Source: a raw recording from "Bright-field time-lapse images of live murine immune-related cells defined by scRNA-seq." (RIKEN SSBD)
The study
The depositors filmed single live mouse cells, then isolated each with an automated cell picker and assigned its type by single-cell RNA sequencing. One set covers three cell lines (T cell, leukemia, hematopoietic progenitor), the other primary blood CD4+ T, CD8+ T and B cells.

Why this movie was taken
It is one of many single-cell recordings linking label-free images to a sequenced cell type, and was not chosen for an event. This cell was typed as the leukemia line; the file name suggests the three lines were imaged as a mixture. No treatment, stimulus or control is recorded; medium, temperature and substrate are unknown. Greyscale bright field, inverted Nikon Ti2-E, 20x objective, one focal plane; brightness is optical contrast and depends on focus, not a reporter. Single panel, 30 frames, 1 min apart, 0 to 29 min. The field is 32 x 32 µm, enlarged 4x to 0.08 µm per pixel, with one fixed contrast and no frames dropped or averaged. The crop appears re-centred on the cell in each frame (inferred), so travel across the dish cannot be read.

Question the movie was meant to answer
What do the outline, surface and visible interior of this cell look like over 29 min, and do they change?

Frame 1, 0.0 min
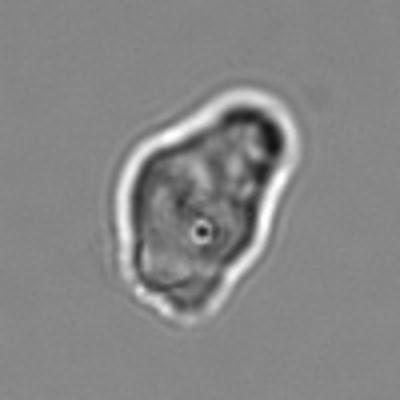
This is a single living mouse leukemia cell, typed afterwards by sequencing. Its contrast comes from differences in refractive index and thickness. Cells of this kind have a large nucleus in relatively scant cytoplasm, enclosed by a membrane tethered to a contractile actin-myosin cortex. With weak cortical tension or adhesion they can round up. When the cortex is uneven, actin polymerisation pushes out protrusions, or internal pressure lifts the membrane off the cortex as blebs, while myosin draws other regions in. With no stimulus recorded, the movie probes how far this cell reshapes itself over 29 min.

The cell is already polarised, about 18 µm long and 10 µm wide, with a broad body tapering into a blunt knob. The knob holds coarse, grainy contents and has a dark, probably thick edge, which would fit a uropod-like rear where organelles gather. The opposite end carries a small, smoother cap, with a thin arc marking its base. That is probably a bleb with the old cortex beneath it, or a thin lamella. Direction of travel cannot be read, so front and rear remain guesses. The smoother broad region probably contains the nucleus, and the ringed dot is probably a lipid droplet or dense vesicle. The continuous outline suggests an intact cell.

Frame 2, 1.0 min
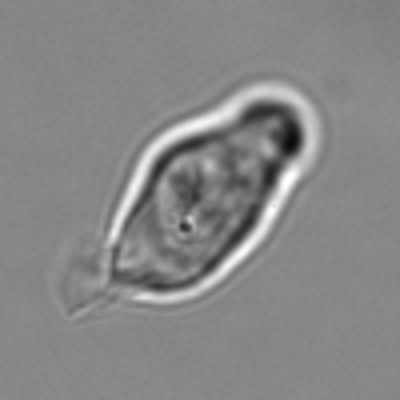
The cell has stretched along its long axis and sent out a very thin sheet from the end opposite the knob. The sheet reaches about 5 µm past the body within one minute. It is flat, nearly transparent and angular, with one straight edge that may be a fold or an actin-bundled rib. That favours a lamellipodium driven by branched actin polymerisation over a bleb, which would swell out rounded and full of cytoplasm. The cap seen at this end earlier is gone; it may have flattened into the sheet or been withdrawn, so its identity stays open.

The body has narrowed slightly and the knob is set off by a clearer neck, consistent with myosin contraction at the sides and rear. Relative to faint fixed marks in the background, the body has shifted about 1 µm toward the sheet while the knob has barely moved, so the front is stretching away from a lagging rear. This strengthens the reading of the knob as a probable uropod. An oval boundary in mid-body is now clearer and probably outlines the nucleus. The dense dot has lost its even ring, perhaps by shifting in depth.

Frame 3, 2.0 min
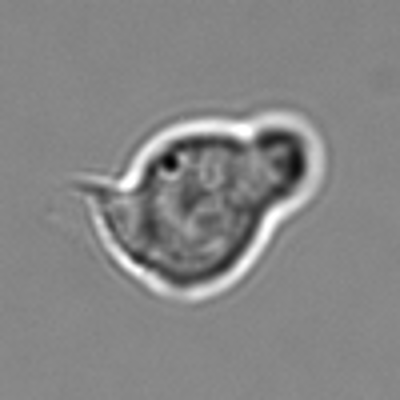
The cell has stepped forward in the direction of its sheet and drawn its rear up behind it, shortening from about 21 to 18 µm while its body rounds out. Against the fixed background, body and knob have both advanced about 4 µm in this minute. The shortening therefore comes largely from rear retraction, probably myosin-driven, rather than from the front simply being pulled back. The body edge has moved into part of the ground the sheet covered, and the rest of the sheet is gone, leaving a narrow, pointed process about 4 µm long beside a small wedge of smooth cytoplasm. That process may be folded sheet, a sheet seen edge-on or a retraction fibre.

The knob persists with a sharper neck, especially on one side, consistent with local cortical contraction. It trails during this step, as a uropod would: in migrating T cells the lamellipodium extends forward and the uropod is retracted behind it (PMC2808253).

The dense dot has moved from mid-body to just beneath the side membrane, farther than the cell's slight turn explains. The cell may have rolled about its long axis, or cytoplasmic flow may have carried the dot; its darker look probably reflects a new depth.

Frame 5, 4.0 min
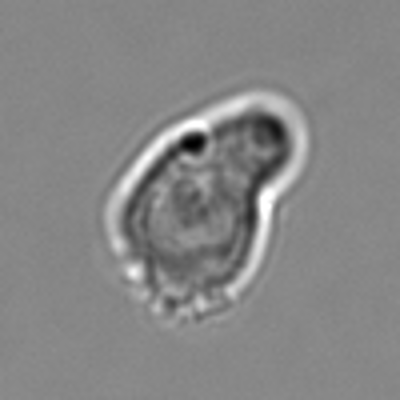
The cell keeps crawling for one more minute and then stalls, spreading and crumpling its front while turning it to one side. By 3 min body and knob have advanced another 3–4 µm, and a faint, rounded fan reaches roughly 6 µm from the body, replacing the narrow process. By 4 min the body edge has moved up by about 3 µm into the fan's ground, but the fan itself is gone, leaving a crumpled margin of small folds or buds. Branched actin probably pushed the fan out, and the body followed only part of the way before the remaining membrane buckled into ruffles. Small blebs could look similar, but the smooth outline elsewhere argues against general blebbing.

The front has swung sideways while the knob persists, so the cell is now bent, with its neck lost on one side and deepened on the other. Asymmetric cortical contraction could do this.

The dense dot has neared the knob by about 4 µm over both minutes, mainly because the knob came forward while the dot moved much less relative to the dish. That fits rearward flow of the cortex relative to the advancing cell, though rolling remains possible. A rounded central zone with darker patches is now clearer, probably the nucleus with nucleoli.

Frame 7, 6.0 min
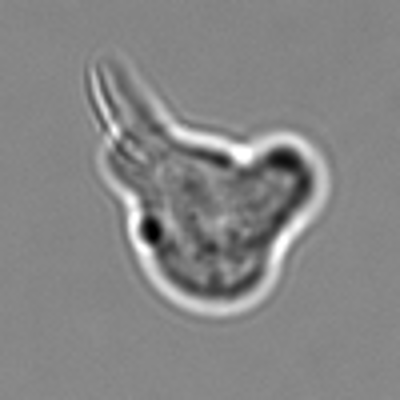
The cell has recoiled from its old front and built a new process in a different place, becoming three-cornered. At 5 min the body and knob have slid back about 3 µm toward the rear. A ragged, angular sheet along one flank and a small folded spike lie roughly where the cell's margin stood a minute earlier, so they are probably membrane still held there as the body withdrew. By 6 min that end is smooth and rounded, while a blunt process about 7–8 µm long rises from the flank, roughly 100° from the knob rather than opposite it, and reaches well beyond any earlier margin. Branched actin has probably shifted to the new site, with contraction rounding off the old one. The process thins toward its tip and carries lengthwise streaks, probably folds or actin bundles in a lamella. That argues against a bleb.

The knob persists, but its deep notch has moved to the side facing the process.

The dense dot has reversed, ending about 5 µm farther from the knob by 5 min. About half of this is the knob's own recoil and the rest is movement of the dot, so steady rearward flow is unlikely; rolling or cytoplasmic streaming fits better. The nuclear outline is lost among grainy contents, perhaps through rolling or a focus change.

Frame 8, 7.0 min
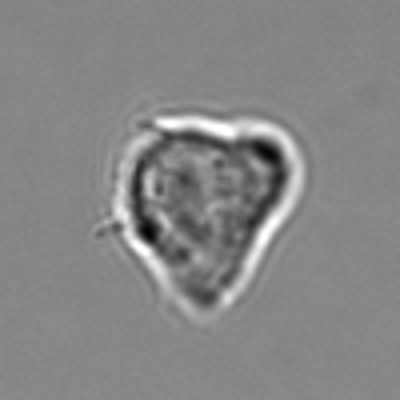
The cell has withdrawn the flank process within one minute, pulling into a compact, blunt triangle about 13 by 15 µm. Actin disassembly and myosin contraction probably outpaced growth here, and the body has edged another 1–2 µm back toward the rear; so fast a loss suggests that this process was weakly attached. The flank is now smooth, with a thick-looking rim and only a tiny nub near the former process. A thin spike about 2 µm long stands out farther along, beside the dense dot. It could be a retraction fibre or a new filopodium.

The formerly rounded end opposite the lost process now tapers to a point. Its distance from the dense dot has hardly changed, so narrowing of the flanks explains this better than outward growth, although the fainter tip edge could be the start of a thin sheet.

The knob keeps its dark edge, but its notch has nearly flattened, so the neck is a transient contraction rather than a fixed structure. The dot has barely moved within the cell, so rolling or streaming has paused.

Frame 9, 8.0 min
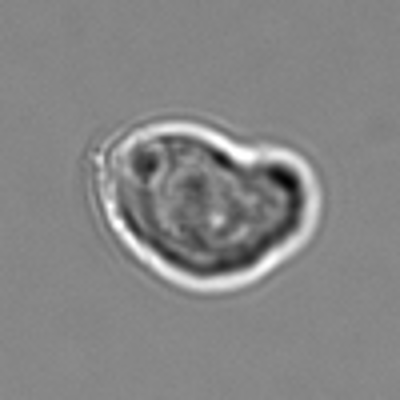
The cell has drawn in its pointed end and regained a two-ended shape, about 18 µm long and 12 µm wide, with the knob opposite a broad, rounded end. The former point is now a smooth curve, so the thin sheet I thought might be starting there did not develop. Cortical myosin contraction has probably pulled it in. The spike is no longer distinct; the broad end instead carries a faint, uneven margin with tiny beads, perhaps a narrow lamella or folded remnants of withdrawn membrane.

The notch beside the knob has deepened again, supporting recurrent local contraction at the neck. The knob's dark edge again outlasts these changes.

The dense dot, if the same structure, now looks larger and softer inside a pale ring, probably at another depth. It remains about 11 µm from the knob's dark edge, so turning of the whole cell could explain much of its shift without streaming. A rounded central outline has returned, probably the nucleus coming back into focus.

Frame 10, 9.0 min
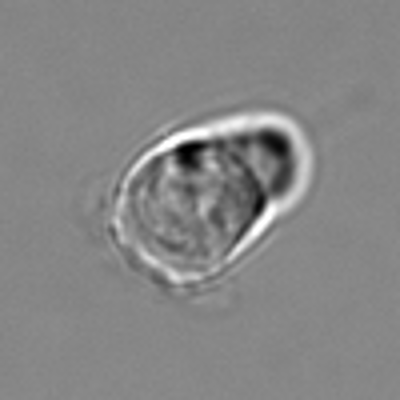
The cell has separated its two ends more sharply: a nearly round body about 12 µm across now meets the knob at a curved dark boundary that runs inward from a new notch. The notch has switched flanks while the old one has smoothed out, so contraction at the neck is probably shifting around it, although rolling of the cell would also swap the sides. The boundary may be the nucleus pressed against the neck, or a constricted cortical fold seen from above. The knob now looks smoother inside, so its coarse grains have moved away or out of focus.

Opposite the knob, the body edge has thinned, and very faint patches extend about 2 µm beyond it. These are probably new, patchy lamellae, supporting the reading of this end as the active front, although the cell as a whole gains no ground this minute.

A dense wedge lies under one flank, about 7 µm from the knob's dark edge. If it is the old dot, it has moved about 4 µm knobward, which would need rolling or streaming rather than simple turning. However, a second dark patch already lay beside the notch on this flank at 8 min, about 5 µm from the knob's edge, and is at least as likely a source. The dot's identity is therefore uncertain here; a membrane fold is also possible.

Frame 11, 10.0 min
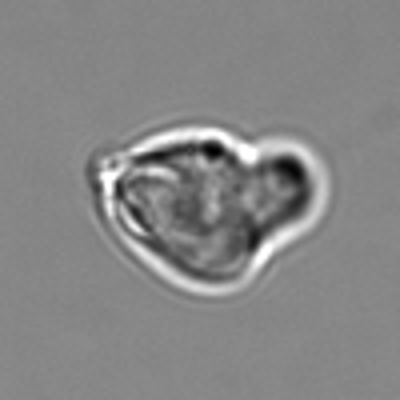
The cell has tightened its neck from both sides and gathered its front into a narrow point. A new notch indents the flank that was smooth at 9 min, while the opposite one persists, so contraction probably now acts around more of the neck rather than simply switching sides. The dark boundary across the neck has mostly gone and grainy material runs into the knob, suggesting that a transient fold or nuclear position, not a lasting partition, produced it.

At the other end, the faint lamellar patches have disappeared and the formerly broad edge tapers to a small, crumpled tip. Weakly attached membrane has probably been withdrawn and bunched there. Two sharp arcs just behind the tip are probably membrane folds or edges of overlapping lamellae, although a vacuole boundary is possible.

The dense wedge is again a compact spot beneath the flank, still about 6–7 µm from the knob's dark edge. That favours an internal body over a membrane fold and shows little net movement this minute.

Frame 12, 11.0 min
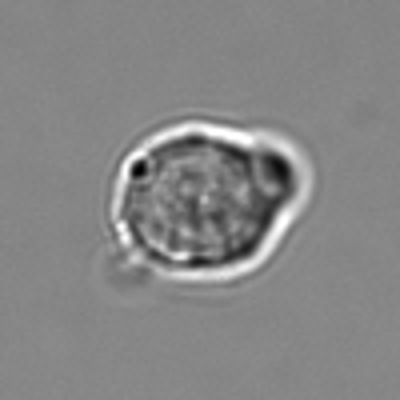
The cell has relaxed its neck, drawn in its crumpled tip and rounded up, shortening from about 18 to 15 µm while staying about 12 µm wide. Both neck notches have nearly flattened and the knob is now a shallow bulge, so the two-sided constriction seen at 10 min was brief. The knob has probably been partly absorbed into the body as neck contraction eased and cortical tension evened out, but its dark edge persists.

Nearly opposite the knob, a faint, rounded sheet extends about 3 µm from a small beaded patch of margin. It is probably a new actin-driven lamella, although a small, flat bleb could look similar.

The arcs behind the former tip have gone, favouring folds over a lasting vacuole. Mottled contents now fill the round body, and the nuclear edge is unclear.

A dense spot now lies beneath the front margin, about 12 µm from the knob's dark edge. If it is the same dot, it has moved roughly 5 µm away from the knob, which fits rolling or streaming; a small dark patch near its old position leaves that identity uncertain.

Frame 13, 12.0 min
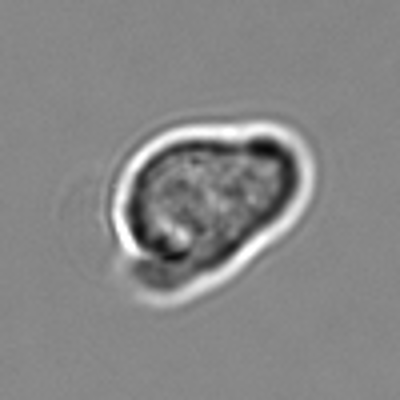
The cell has surged forward about 6 µm in one minute, front and rear together, and elongated from about 15 to 18 µm. The knob has moved nearly as far as the body, so the rear was retracted in step. The ground where a small faint sheet stood a minute ago now lies under the body, and beyond it the front carries a blunt lobe. The lobe is about 4 µm across, smooth and free of grains, and continuous with one flank. A dark, sharply curved line marks its base. Cytoplasm has probably pushed into the leading end, either as a thickening lamella or as a bleb with old cortex at its base; the bleb reading I kept as an alternative at 11 min gains weight. A very faint, wrinkled arc about 4 µm beyond the neighbouring margin stands well outside the cell's optical fringe, so it is probably a new, extremely thin sheet.

The knob has broadened into a blunt end with mottled contents and no inner boundary, and its dark edge is now concentrated on one flank. This supports partial absorption into the body, although the thicker rim all round suggests that focus has changed too.

The dense spot has left its former site within the cell. Dark patches at the lobe's base may include it, which would fit rolling or streaming.

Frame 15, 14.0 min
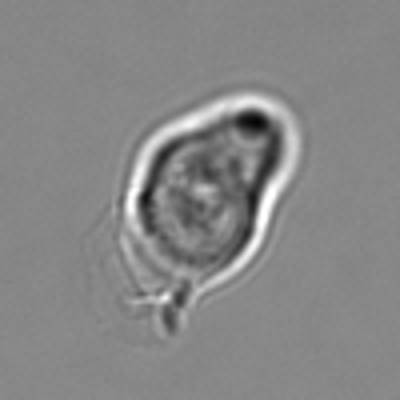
The cell advances for one more minute behind a broad, clear rim, then stalls and crumples its front into folded membrane. By 13 min body and knob have moved another 3–4 µm, and a grain-free crescent about 2 µm wide lines much of the leading margin. By 14 min the cell has moved little further, and the crescent has given way to a creased sheet along one side, a dark, twisted process about 4 µm long and a sharp, needle-like side spike. Branched actin, perhaps with cytoplasmic inflow, probably widened the front; once the body stopped following, the sheet buckled, perhaps where it was poorly attached. The creases favour a thin lamella over a persistent bleb at 14 min. Faint arcs beyond them suggest that an extremely thin sheet remains.

The body has narrowed to about 10 µm, and the knob has re-emerged, so its absorption was only temporary. A neck notch seen at 13 min has since smoothed out, consistent with transient contraction.

The knob's dark edge has condensed into an oval patch with a pale inner border, possibly a dense organelle or a thick fold. The rounded mid-body outline is probably the nucleus. The earlier dense dot can no longer be identified securely.

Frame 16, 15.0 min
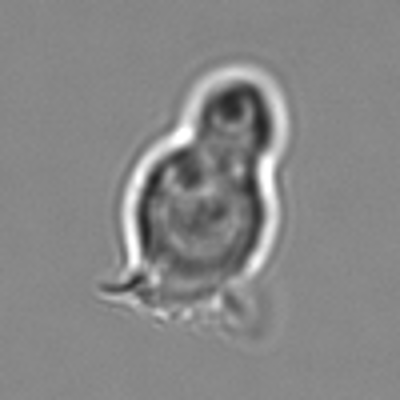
The cell has surged again, its body moving about 6 µm onto the ground ahead of it in one minute while the knob follows by only about 4 µm. The lagging rear is drawn out into a distinct rounded lobe about 5–6 µm wide behind a neck pinched from both sides. The deeper notch lies on the flank that was nearly straight a minute ago, fitting brief, shifting cortical contraction as well as stretch from the advancing body.

At the front, the side sheet and needle-like spike are gone, and the body now covers ground where folded membrane projected before. A beaded, creased margin spans most of the body's width, with a curved dark process at one corner, perhaps another folded sheet edge, and a faint fan reaching about 3–4 µm from the other. Actin-driven spreading has probably shifted across the front while membrane buckles elsewhere.

The knob's dense patch is now rounder, pale-rimmed and set inside the edge, which favours an organelle or vesicle over the thick fold I also allowed. Endo-lysosomes gather in the uropod of polarised T cells (PMC13503823), so a large lysosome-like body is one candidate. A rounded outline enclosing dark patches, probably the nucleus, remains in the main body and has not entered the knob.

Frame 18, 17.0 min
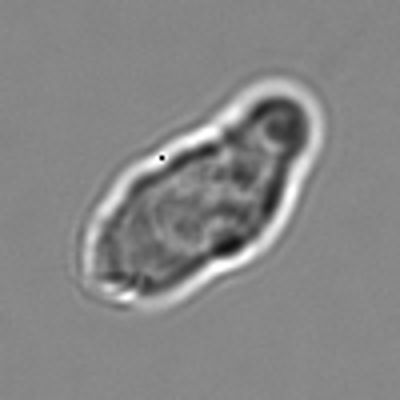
The cell has stopped travelling and remodels its front in place. At 16 min the body has drawn back 1–2 µm, exposing a smooth, grain-free lobe that reaches about 6 µm beyond it. Relative to the dish, the lobe's tip lies little farther out than the fan and ruffles a minute earlier, so much of its length comes from the body's retreat. A straight, dark rod borders one side, probably the folded sheet edge or an actin bundle. By 17 min the lobe's basal lines have gone and the cell is about 22 µm long and 8–9 µm wide, with a thick, blunt front and only small folds at its tip. This front has swung about 20° sideways, off most of the ground the lobe covered. Cytoplasm may have filled the lobe as it swung, pushed by flank contraction, or a new front may have grown beside it; a broad bleb remains possible.

A shallow waist on one flank, some way behind the former base of the lobe, holds a dense wedge, perhaps the dark spot seen more centrally at 16 min, carried sideways by rolling or streaming, or thickened cortex.

The neck notches have become shallower, but the knob keeps its pale-bordered patch, supporting a persistent organelle there.

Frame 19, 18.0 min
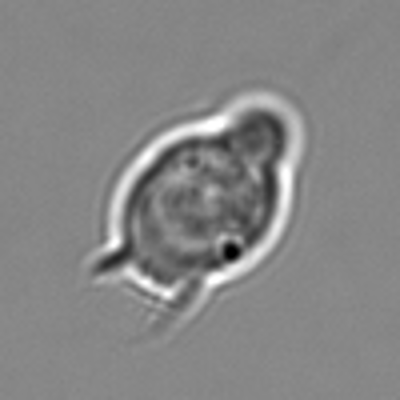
The cell has pulled its thick front back into the body within a minute, shortening from about 21 to 17 µm and widening to about 11 µm. The knob has hardly moved relative to the dish, so this is a true withdrawal of the front rather than the rear catching up. The extension at 17 min was therefore no more lasting than the earlier sheets. Myosin contraction probably drove cytoplasm rearward, while two processes stand out at the front corners: a dark, tapering spike nearly 4 µm long, and a paler, streaked process reaching about 6–7 µm before fading. The spike lies close to the former front and could be a fold or fibre left as the body withdrew. The paler process reaches beyond ground the cell covered a minute ago, so it is more likely a new actin-driven extension. The creased margin between them favours a collapsed front.

The shallow waist has gone, but its dense wedge has become a sharp, round spot with a partial pale ring, which favours an internal body such as a lipid droplet over thickened cortex. It has hardly moved within the cell.

The neck notches have deepened again on both flanks. The knob's patch is paler, probably at another depth, and the rounded, probably nuclear outline remains in the main body.

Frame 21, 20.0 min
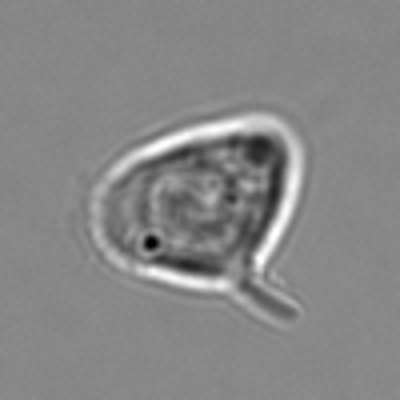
The cell has surged forward about 6 µm behind a new sheet, knob and body together, and then held its ground while rounding its front. By 19 min the body has moved past the place where the spike stood. A wrinkled, nearly transparent sheet reaches about 6 µm beyond a straight body edge, bordered by a dark line resembling the earlier spike. If it is the same structure, it travelled forward with the cell and is a folded sheet edge, not a fibre fixed to the dish. By 20 min the sheet is gone and a smooth, rounded front has formed, turned toward one flank and overlying only part of the sheet's ground. Branched actin probably spread the sheet; cytoplasm may then have been pushed into one side of it.

The dense dot shifted about 5 µm in the last minute, from a flank into the front, but stayed about 11 µm from the knob's patch. It has swung around rather than moved lengthwise, so rolling or turning explains it at least as well as streaming. A rod about 5 µm long now projects from the opposite flank. It lies several micrometres rearward of any part of the sheet, so it is a new extension, or sheet membrane swept back, rather than membrane left in place.

The knob has lost its neck and become a blunt corner, but keeps a dark patch, again suggesting a persistent organelle. The probable nucleus stays central.

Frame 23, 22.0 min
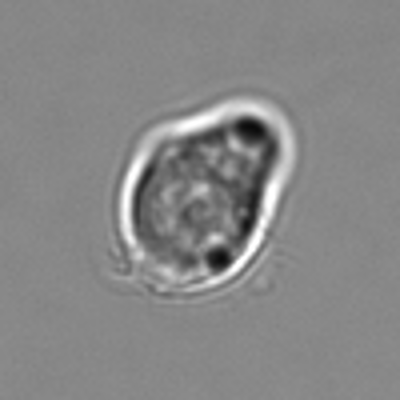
The cell has collapsed its newly filled front and turned its active edge toward the flank that carried the rod. By 21 min the rod is gone, and the smooth front has tapered into a beaded, crumpled point with a forked tip, stretching the cell to about 21 µm. By 22 min it has drawn this point in and shortened to about 17 µm, leaving small folds and a thin crescent along the end that now faces the knob. The knob has stayed almost where it was relative to the dish, so the extension won no ground. Contraction probably outran actin-driven spreading, bunching poorly anchored membrane. Faint arcs beyond the margin may be a very thin sheet or optical fringes.

The dense dot stays about 11 µm from the knob's patch while swinging around it by some 35°. This again favours turning or rolling of the body over lengthwise streaming.

The knob has regained a shallow waist, and its dark, pale-bordered patch persists. Both dense bodies now look alike, so they may be similar organelles, perhaps lipid droplets. The probable nucleus remains in the main body, less sharply outlined.

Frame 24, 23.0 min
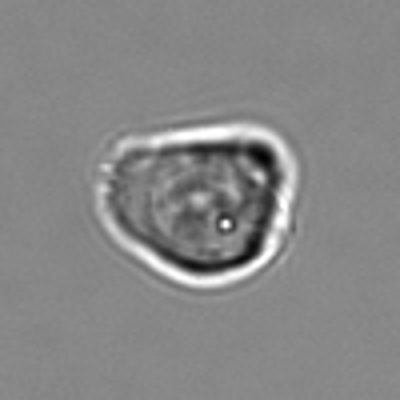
The cell has pulled in its folded front and flattened its knob, becoming a compact, three-cornered body about 16 by 13 µm. The waist has gone, so this neck contraction was as brief as the others, and contraction more evenly spread around the cortex probably drew both ends in. A blunt end with a small beaded margin now points roughly 120° from the knob's dark patch, whereas the earlier folds lay almost opposite it. The active edge has probably shifted again, or body rotation has carried it there.

The dense dot, if the same structure, has left the margin and come about 4 µm closer to the knob's patch. It now has a bright centre and dark ring, the reverse of its dark centre and pale ring at the start, which indicates that it has crossed to the other side of focus. Rolling explains both changes well; streaming could too. This optical reversal fits a small, round, refractile body, such as a lipid droplet. It overlaps the edge of a rounded central outline, probably the nucleus, so it may lie above or below it. The knob's patch persists beneath its corner.

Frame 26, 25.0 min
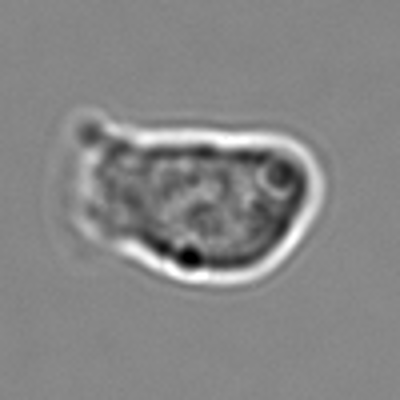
The cell has broken its compact shape and surged forward again, about 5 µm in a minute, with a rebuilt front almost opposite the knob. At 24 min it is still rounded and has barely moved, about 16 by 14 µm, with a very faint fan reaching about 3 µm beyond its blunt end. By 25 min the body has advanced through the fan's ground as a broad, grainy lobe, the knob has followed by about 3–4 µm, and the cell is about 19 µm long. This fits branched actin spreading a sheet before cytoplasm, probably pushed by contraction, moves in behind it. A faint outer arc suggests that a thin sheet still leads. A dark bead about 2 µm wide on a short neck at one front corner is probably folded sheet membrane, or a small bleb.

The dense dot first moves about 3 µm from over the central region to the side membrane, losing its bright centre, and then keeps about 10 µm from the knob's patch as the cell advances. Rolling and then carriage with the body could explain this, though streaming remains possible.

The knob still lacks a neck, but its patch is now a round, pale-rimmed body, strengthening the organelle or vacuole reading. The probable nuclear outline has blurred.

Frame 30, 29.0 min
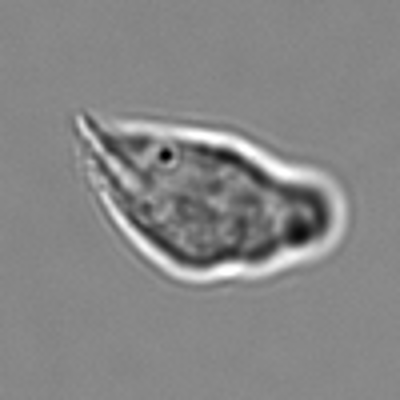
The cell has repeated its cycle of front collapse and rebuilding with little net progress, then stretched again to about 21 µm. By 26 min contraction has rounded off the broad lobe, leaving a soft, probably out-of-plane process about 4–5 µm long. A short, creased front follows at 27 min, gathers into a pleated point at 28 min as body and knob slip back about 2 µm, and ends as a long, tapered sheet with a sharp lengthwise ridge. The ridge favours a folded lamella over a bleb. The knob rounds off at 28 min, then regains a shallow waist, so its neck stays transient.

The dense dot, if the same body, crosses from its flank into the front by 27 min and ends toward the opposite flank at 29 min. At 28 min a tiny ringed speck at the same distance from the knob's patch is probably the dot close to focus. The knob's patch swaps flanks the other way, supporting rolling about the long axis; forward streaming probably added the roughly 4 µm axial shift at 26–27 min. A clear oval at 27 min is probably the nucleus.

Over 29 min the cell has travelled about 22 µm net relative to the fixed background, with the knob trailing. It gained its ground in a few bursts of 3–6 µm per minute, separated by pauses and small recoils in which only the front was remodelled.

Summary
This leukemia cell crawls with a lasting two-ended organisation while repeatedly rebuilding its front. The crop follows the cell, but faint fixed background marks show that it travelled about 22 µm net in 29 min, with the knob trailing. It advanced in bursts of about 3–6 µm per minute (1–3, 11–13, 14–15, 18–19 and 24–25 min), in which the knob followed body and front. Between bursts it stalled or recoiled, by about 3 µm at 4–5 min. The front sends out thin, nearly transparent sheets (1, 3, 16, 19, 24 min), probably driven by branched actin. The body moves onto ground ahead of some; others buckle into folds, spikes or pointed tips (5, 10, 14, 18, 21, 28 min), which suggests uneven attachment rather than none.

The cell shortens and rounds (11, 23–24 min), becomes three-cornered (6–7 min), and ends stretched to about 21 µm. The knob trails as a uropod would. It is partly absorbed at times but returns; its neck tightens and relaxes on shifting flanks, fitting transient contraction, and a dark edge or patch usually marks it. The probable nucleus stays in the main body. A refractile dot shifts position and depth, probably through rolling, turning and some streaming. The continuous outline suggests an intact cell.

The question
The movie answers partly. It shows clearly that the outline and surface change throughout: tapered with a knob at 0 min, a blunt triangle at 7, an oval with a smooth lobe at 12, a rounded body with two front processes at 18, and elongated with a ridged sheet at 29. Flanks stay mostly smooth while the front folds and spreads.

The interior is less clear. Grainy contents, a dense dot and a patch in the knob are visible, and a probable nuclear outline comes and goes (18 min is among the clearest). One focal plane cannot separate rearrangement from rolling or focus change. Another leukemia cell from the same plate carries an even larger knob and also travels with it trailing, whereas one T-line and one progenitor cell stayed nearly round and in place. So few cells cannot show what is typical of the line.

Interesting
1. The front is labile but the rear pole persists and trails. Rear-organised contractility may hold polarity without a recorded stimulus; in T cells, Rho signalling is needed for uropod extension and rear detachment (PMC2808253). I am confident of the pattern, not of the mechanism. Imaging myosin II and F-actin, with and without ROCK or myosin inhibitors, would test it.

2. Travel is intermittent: sheets or processes precede the bursts, but similar fronts at 6, 9 and 21 min gain no ground. Attachment or rear release, rather than actin spreading alone, may decide which fronts succeed. I am confident of the bursts and only moderately of this link, because one-minute sampling hides the order of events. Faster volumetric imaging of membrane and actin, Arp2/3 inhibition, and adhesive versus non-adhesive substrates would separate these causes.

3. The dense dot and the knob's patch swap flanks in opposite directions late in the movie (25–29 min), suggesting that the cell rolls about its long axis. Confidence is moderate to low, because the dot's identity is uncertain at times. Tracking both bodies in fast z-stacks with surface-bound beads would distinguish rolling from streaming. A neutral-lipid dye and a lysosomal dye would test what they are, since endo-lysosomes gather in the T cell uropod (PMC13503823).

